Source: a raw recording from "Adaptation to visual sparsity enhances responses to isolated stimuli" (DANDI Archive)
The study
The authors use two-photon microscopy to image genetically targeted motion-vision neurons in the optic lobe of living, head-fixed Drosophila viewing light and dark patterns, and ask whether and how these neurons adapt to stimulus sparsity, that is, whether contrast changes are rare and isolated or dense.

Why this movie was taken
It is one of many recordings across cell types and flies, not chosen for what it shows, and may be uneventful. It shows Mi1 neurons (ON-pathway medulla cells) in a 2-7-day-old female (+;ArcLD;R19F01) expressing the voltage sensor ArcLight, slightly dimmer when depolarised. Top: fluorescence. Bottom: difference from each pixel's clip median (grey none, white brighter, black dimmer). One plane; first minute of 15 min; 156 frames, each averaging 5 raw frames at a stated 13 frames/s (about 0.38 s per frame; the file also carries a conflicting rate of 3). Stimuli, their times and the scale are not recorded. Averaging and smoothing hide fast or fine signals. Background was subtracted; motion and bleaching were not corrected. Alignment jumps were undone in 18 raw frames; remaining whole-image jumps are not neural. Paired black and white edges may be motion, faint stripes stray stimulus light, speckle photon noise.

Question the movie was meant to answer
Does Mi1 fluorescence change during the first minute of the visual stimulation recording, and if so where, when and in which direction?

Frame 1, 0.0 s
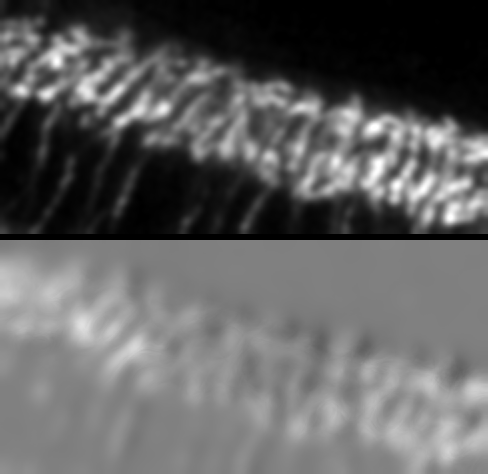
Mi1 neurons carry light-increment signals through the fly's medulla, with one cell per column repeating across the visual field. In other work, light hyperpolarises photoreceptor-driven L1 cells. This reduces their inhibitory glutamate release onto Mi1, which depolarises and excites the direction-selective T4 dendrites in layer M10. Mi1 responses are largely graded, so a voltage sensor suits them: ArcLight in the membrane should dim slightly when light excites the cell. The experiment asks whether these responses adjust to how rare or dense contrast changes are.

Here the columns lie side by side, their labelled arbors forming a band with outer and inner tiers joined by slanted neurites. These are probably the M1 and M5 arbors, where Mi1 receives much of its input, and the thin processes leaving the inner side are probably axons heading for M9–10. No cell bodies are evident.

Most of the band is brighter than its clip median, especially toward one end, and the axons are faintly brighter too. Taken literally, this means more hyperpolarised cells, but later bleaching would also make the first frame look bright. The dark fringe along the outer edge suggests a slight tissue displacement. One frame therefore establishes neither resting voltage nor a visual response.

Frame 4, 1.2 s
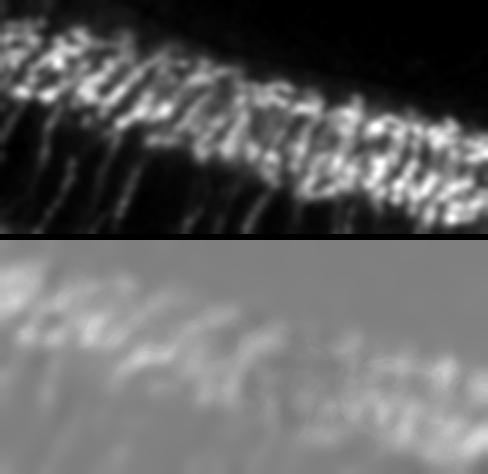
The Mi1 population shows no sustained voltage change in this first second. Most arbors, particularly at the two ends of the band, stay brighter than their clip medians, as later bleaching or drift would predict.

The nearest thing to a response is in the central columns, where both arbor tiers dip below their medians at about 0.4 s, return above them by 0.8 s, and lie near them at 1.2 s. Mi1 cells sharing a patch of visual field could depolarise together this way when light increases there, since ArcLight dims with depolarisation. However, the dip fills a single averaged frame and comes as the brain shifts: the dark fringe along the outer arbors fades and the axons move slightly sideways. Displacement, perhaps with a small focus change, is therefore at least as likely. A dip recurring in these columns without a shift would favour a visual response.

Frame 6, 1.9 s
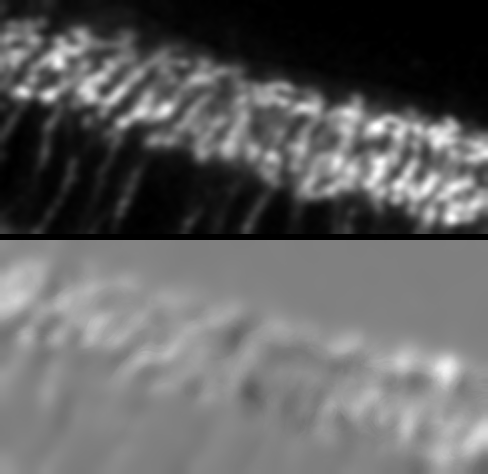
The Mi1 cells still show no clear population-wide voltage response. The central columns dim again, but only in patches: a small spot in the inner arbor tier falls below its median by 1.5 s and stays there at 1.9 s, joined by a second spot nearer the outer tier. Local depolarisation would dim ArcLight this way.

However, the dimming comes with signs of movement. Toward one end of the band, outer-tier tips grow brighter while the region just beneath them darkens. Mi1 is a small neuron in which graded voltage probably spreads well between its tiers, so opposite changes so close together along a column fit a slight outward shift of the arbors better than excitation. The recurrence therefore does not meet the test of a dip without a shift.

The general excess brightness of the remaining arbors weakens slightly and unevenly, which bleaching, refocusing or a weak depolarisation could each produce.

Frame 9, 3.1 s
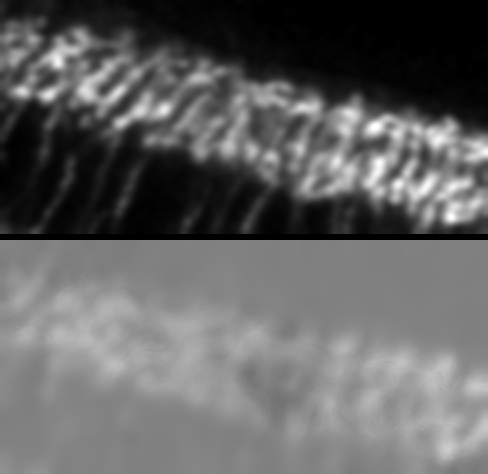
The Mi1 population again shows no coordinated voltage response, but much of its earlier patchwork now looks mechanical. Until 2.7 s, neighbouring arbor pieces keep opposite signs. By 3.1 s the labelled band and axons have moved slightly sideways, and the contrasts soften into a diffuse excess over both tiers. Voltage would have to change differently in many cells at once to do this, whereas tissue returning near its usual position explains it simply.

What remains, a modest brightness in most columns, fits fluorophore not yet bleached; a shared, more hyperpolarised state would look the same.

The central columns are the exception. Their dark spot is strongest at 2.3 s, fades at 2.7 s, then spreads weakly between the tiers at 3.1 s. Surviving the shift makes sideways motion alone a less complete explanation, so weak local depolarisation stays possible, but a focus change could also dim these sparsely labelled neurites.

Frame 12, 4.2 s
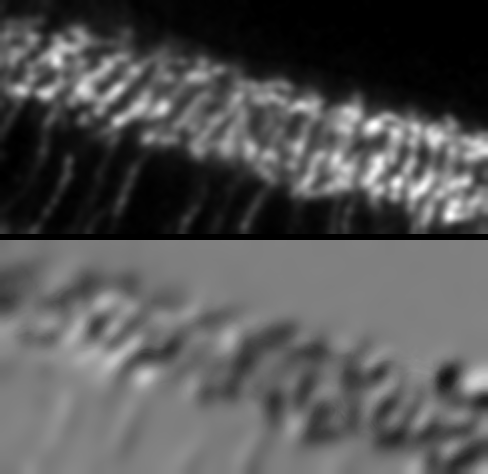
The Mi1 population gives its first candidate voltage response at the end of this interval, overlapped by brain movement. From 3.1 to 3.8 s the cells hold a diffuse excess brightness. Then, within one averaged frame, the whole band loses about 12% of its fluorescence, in both tiers and along its full length, while paired bright and dark edges show that arbors and axons have shifted. A sideways shift only relocates light within the image, so this small displacement cannot account for the loss. Shared depolarisation would dim ArcLight this way, as a light increment over much of the visual field could cause. A brief focus change cannot be excluded, although the arbors do not blur.

The paired edges themselves are mechanical, because excitation would dim active membrane in place rather than outline it with opposite signs. Contraction of head muscles, or pulsation of the gut or hemolymph, could push the brain this way; the fly may also have moved in reaction to the stimulus.

The steadier period weakens the case for the earlier local excitation in the central columns: their dark spot fades by 3.5 s, and the broader slight dimming there reverses by 3.8 s, no larger than earlier flicker.

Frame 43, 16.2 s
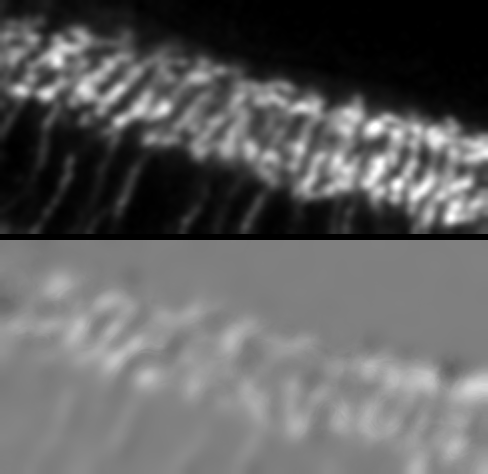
The Mi1 population has settled into shared swings of about 4 s, which ArcLight would report as nearly all columns depolarising together for about 2 s and then hyperpolarising for about 2 s. Movement partly masks the first cycle: the brain lurches inward at 4.6–5.4 s and is back near its place by 5.8 s, and the arbors are bright again from 6.2 s. Both tiers then fall by 8.5 s, brighten at 10.4–11.9 s, fall at 12.3 s, brighten at 14.6–15.8 s and begin to fade at 16.2 s. The fall at 12.3 s is the best single case: the arbors lose about 12% within one averaged frame, almost in place. The 8.5 s fall carries paired edges from displacement.

The dim phases have a shape. After the 12.3 s fall, the arbors are dimmest by 12.7 s, partly recover at 13.1 s, then dim again by 13.8 s. A strong onset depolarisation followed by a weaker sustained one fits Mi1, whose calcium response to full-field light also has a peak and a plateau (PMC13211874).

The bright phases exceed the level before the first fall, perhaps because Mi1 hyperpolarises beyond it when light decreases, though focus may differ after the lurch. Bleaching cannot cause reversible swings.

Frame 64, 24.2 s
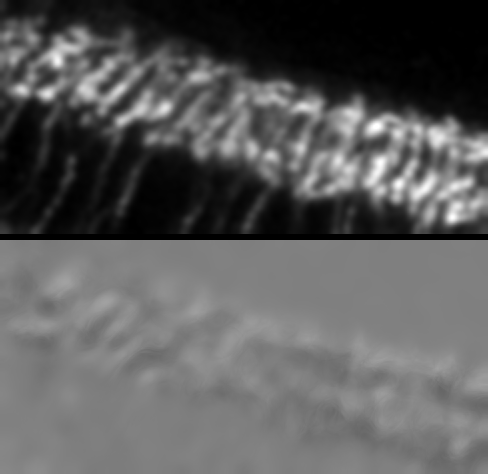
The Mi1 population completes two more cycles of shared dimming and recovery, keeping the roughly 4 s interval. The fade that began at 16.2 s becomes a full fall by 16.5 s, and the arbors stay dim until they brighten at 18.5 s. Nearly all columns are above their medians at 20.0 s, then fall below them in both tiers by 20.4 s, largely in place. They recover through 22.3–22.7 s, are bright until 23.8 s, and at 24.2 s start to fall again. ArcLight would report each fall as shared depolarisation, as a light increment over much of the visual field could cause through weaker L1 inhibition. A focus change or a dip in laser power could also dim the columns together.

Each dim phase again has two parts: the arbors are dimmest within about 0.4 s of the fall, partly recover, then dim again, with the second low at 21.9 s after the fall at 20.4 s. A bright outer rim over a dark line at 21.2–22.3 s shows some outward shift, but the same sequence after the earlier falls suggests a real response shape.

The first drops, about 14–15%, are as large as the earlier ones, so the response shows no sign of adapting yet.

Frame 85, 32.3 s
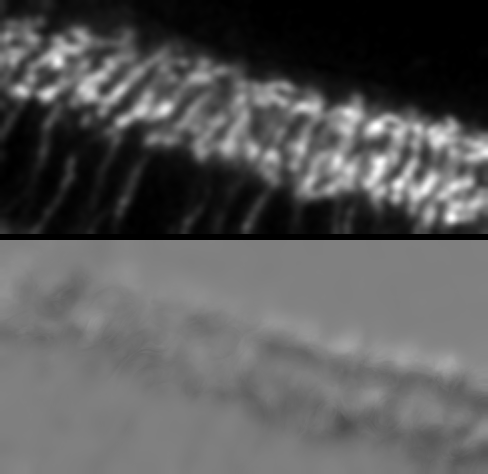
The Mi1 population keeps its rhythm of about 4 s through two further cycles. The fall begun at 24.2 s is complete at 24.6 s, and the arbors stay dim until 26.2 s and brighten by 26.5 s. Both tiers then darken across nearly every column at 28.5–28.8 s, partly recover at 29.2 s, dim again at 29.6–30.0 s, brighten through 30.8–31.9 s and begin to fall at 32.3 s. Such regularity suits alternating light steps over much of the visual field: depolarisation dims ArcLight for roughly 2 s, then relative hyperpolarisation brightens it.

The three-part dim phase now recurs reliably. The early peak and partial recovery could reflect fast excitation curbed by inhibitory feedback; in other work the GABAergic neuron C2 trims Mi1's response to light (PMC13211874). What drives the second, slower dimming is unclear.

Rhythmic brain movement is a poor explanation, because the falls at 24.6 and 28.5 s come with little displacement and the axons dim along with the arbors. Laser power locked to the stimulus remains possible, and the bright outer rim at 32.3 s shows that some displacement contributes there. The initial drops, about 13%, have not shrunk, so nothing yet indicates adaptation.

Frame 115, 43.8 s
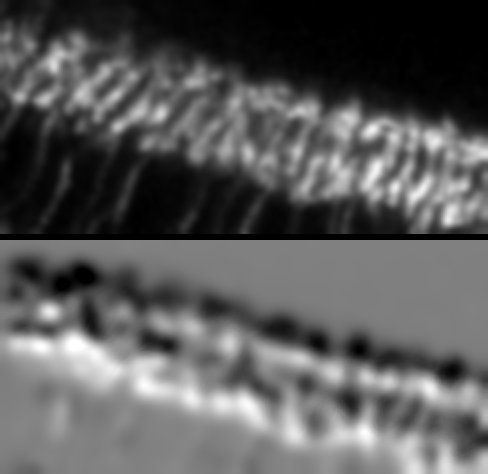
The Mi1 population dims together on the same schedule three more times, at 32.7, 36.5 and 40.4–40.8 s, each time for about 2 s, with bright phases from 34.6 and 38.8 s and a weaker return near the medians at 42.7 s. This steady recurrence strengthens the case for a periodic drive, with ArcLight reporting shared depolarisation during a light phase.

The fall near 40.8 s is the deepest so far, but part of it is probably mechanical. The arbors fade gradually from 39.2 s, before the scheduled fall, while the image softens slightly, and a bright rim appears above the outer tier. The peak followed by a weaker level at 41.5–42.3 s is still likely to be neural in part, since a deep early low and partial recovery also follow the 32.7 and 36.5 s falls, where displacement is smaller.

At 43.5–43.8 s the brain lurches, ending inward and slightly sideways: the outer margin is dark, the inner margin bright, and the axons have shifted too. The band's overall fluorescence barely changes, as expected when tissue moves without a voltage swing, though a small change could be hidden. The reduced bright phase before the lurch probably reflects changed focus. The earlier drops keep their size, so adaptation is not evident.

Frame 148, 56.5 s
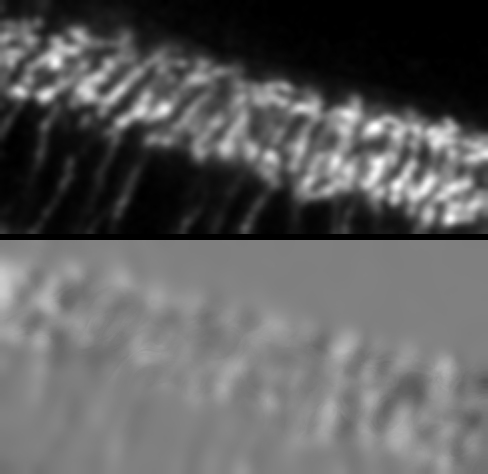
The Mi1 population keeps its cycle through and after the lurch. As the brain settles, the arbors fall at 44.6 s, on schedule, recover by 46.9 s, fall again at 48.5–48.8 s and are bright from 50.8 s. The next cycle is clear: both tiers are above their medians at 52.3 s, fall below them across nearly every column by 52.7 s, brighten by 55.0 s and begin to fade by 56.5 s. The fall and the rise are abrupt, with about 2 s between them. A smooth pulsation would be unlikely to do this; alternating light steps driving shared depolarisation and then relative hyperpolarisation would.

The dim phase is not a flat level. The arbors are darkest at 53.1 s, recover by more than a third of the drop at 53.5 s, then dim again to 54.2 s. The sideways streaks at 53.1 s show slight movement, but the same peak, partial recovery and second dimming follow the other falls, so Mi1 probably gives a transient response on top of a sustained one.

The axons dim and brighten with the arbors, as expected if graded voltage spreads through the cell, though laser power or focus could also be shared. The drops at 48.8 and 53.1 s, about 13–14%, give no sign of adaptation.

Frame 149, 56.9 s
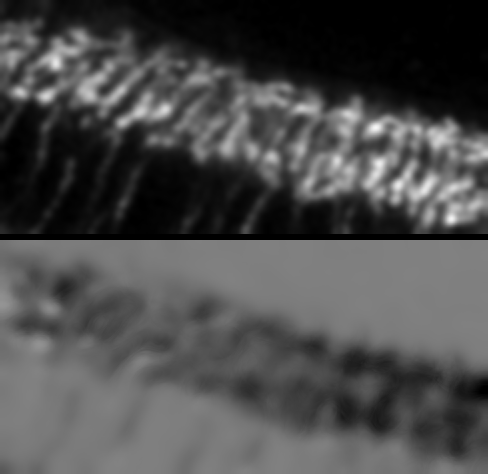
The Mi1 population enters another dim phase, which ArcLight would report as most columns depolarising together. Between 56.5 and 56.9 s, the arbors drop from mixed or slightly bright to below their medians in both tiers across nearly the whole band. This is 4.2 s after the fall at 52.7 s and follows a bright phase of about 2 s, so the on-off rhythm holds into the last seconds of the clip. A light increment over much of the visual field, releasing Mi1 from L1's glutamatergic inhibition, would probably explain it.

The arbors keep their positions, and several axons now darken faintly along their length, as expected if graded depolarisation spreads through the cell. Shared laser or focus changes could also do this. The drop is deepest at the end where the arbors are brightest, so it need not mean stronger excitation there. A few bright patches at the opposite end suggest slight residual movement. The drop shows no obvious weakening, but one switch cannot measure adaptation.

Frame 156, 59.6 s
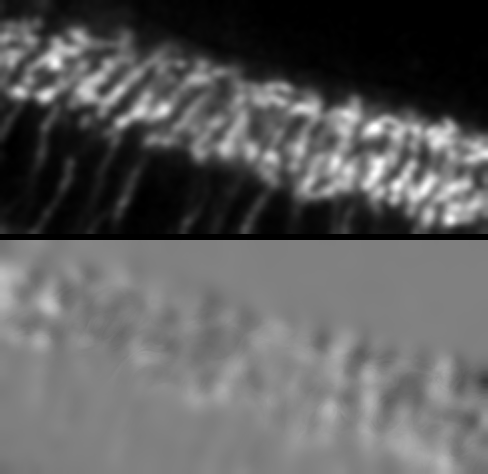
The Mi1 population completes the dim half of its cycle and repolarises, on ArcLight's reading. The arbors stay below their medians from 56.9 to 58.5 s, then rise to just below the median in both tiers across the whole band within one averaged frame, by 58.9 s. That is about 2 s after the fall and 3.9 s after the rise at 55.0 s, so the onset and end of the dim phase both keep to the rhythm. The axon darkening also fades. A light decrement that restores L1's glutamatergic inhibition would probably do this, though laser power or focus could step similarly.

Within the dim phase the cells follow their usual course: deepest at 56.9 s, about half recovered by 57.7 s, and dim again by 58.5 s. Slight movement streaks the 57.7 s frame, but the partial recovery is shared across the band, so it probably reflects a transient depolarisation relaxing before a second, slower one. By 59.6 s the arbors are only modestly and patchily bright, with streaks that suggest residual displacement. This weaker rebound could reflect bleaching or an incomplete bright phase, so it is not evidence of adaptation. Over the minute, Mi1 fluorescence fell and recovered in repeated, column-wide cycles; without stimulus times, their visual origin remains inferred.

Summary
Mi1 neurons relay light increments through each medulla column to T4. In other work, light hyperpolarises L1, which releases less inhibitory glutamate, so Mi1 depolarises and ArcLight dims. Here the arbors, probably in M1 and M5, form two tiers, with probable axons leaving inward. During 0–3.8 s the cells showed no coordinated change, only patchy flicker, much of it from movement. From 4.2 s to the end, both tiers and the axons dimmed and recovered together across nearly all columns, with a period of 4.0–4.1 s. Falls came near 4.2, 8.3, 12.3, 16.4, 20.4, 24.4, 28.5, 32.5, 36.5, 40.6, 44.6, 48.6, 52.7 and 56.7 s. Each dim phase lasted about 2 s: a deep early low, a partial recovery, then a second dimming, probably shared depolarisation during light, followed by relative hyperpolarisation. Lurches at 4.2–5.4 and 43.5–45 s displaced the tissue but did not break the rhythm. A slow loss of several per cent after about 12 s fits bleaching or drift.

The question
Yes. Mi1 fluorescence falls by about 13% and recovers, in both arbor tiers of nearly every column, 14 times from 4.2 s onward. The fall is the direction ArcLight gives for depolarisation. The cleanest evidence is the steps at 12.3, 20.4, 28.5, 52.7 and 56.9 s, which are largely in place; the first, at 4.2 s, overlaps movement, but the whole field loses light, which a sideways shift cannot do. Position and sharpness changes explain little of the rhythm. Three of four other ArcLight recordings of Mi1, from other flies, show the same period at nearly the same times (the fourth drifted strongly and showed none), so the drive is probably the stimulus programme, not the fly's own movement. Stimulus times are missing, so a visual cause is still inferred, and a laser or detector change locked to the stimulus is not excluded. The size of the initial drop shows no trend over the minute, so this clip gives no sign of adaptation to this repeated stimulus; it cannot test sparsity.

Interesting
1. The dim phase has a transient and a sustained part, then a second dimming before it ends. Mi1 calcium responses to full-field flashes also peak and fall to a plateau, and silencing the GABAergic neuron C2 enlarges that peak (PMC13211874); GABA receptors help sustain the plateau (PMC6845231). The second dimming is not explained by this. Fairly sure of the shape, which recurs in other flies; unsure of its cause. Test with light steps of several durations, faster imaging, C2 silencing and a voltage-insensitive fluorophore.

2. Columns swing by nearly the same fraction across the whole band, and the axons follow. A full-field light step would do this, and Mi1 does respond to one (PMC13211874), despite any inhibitory surround; so would a change in laser power. Fairly sure of the uniformity, unsure of its cause. Test by varying patch size and by recording laser power.

3. The rhythm starts at about 4 s, together with the first lurch. Other flies' ArcLight recordings fall at the same moment, and in a fly with a calcium sensor Mi1 activity begins then too, so stimulation probably started there. The lurch may be a reaction to it, but a second lurch without a stimulus onset argues for caution. Low confidence for the link to movement. Test with stimulus timestamps and leg or body video.

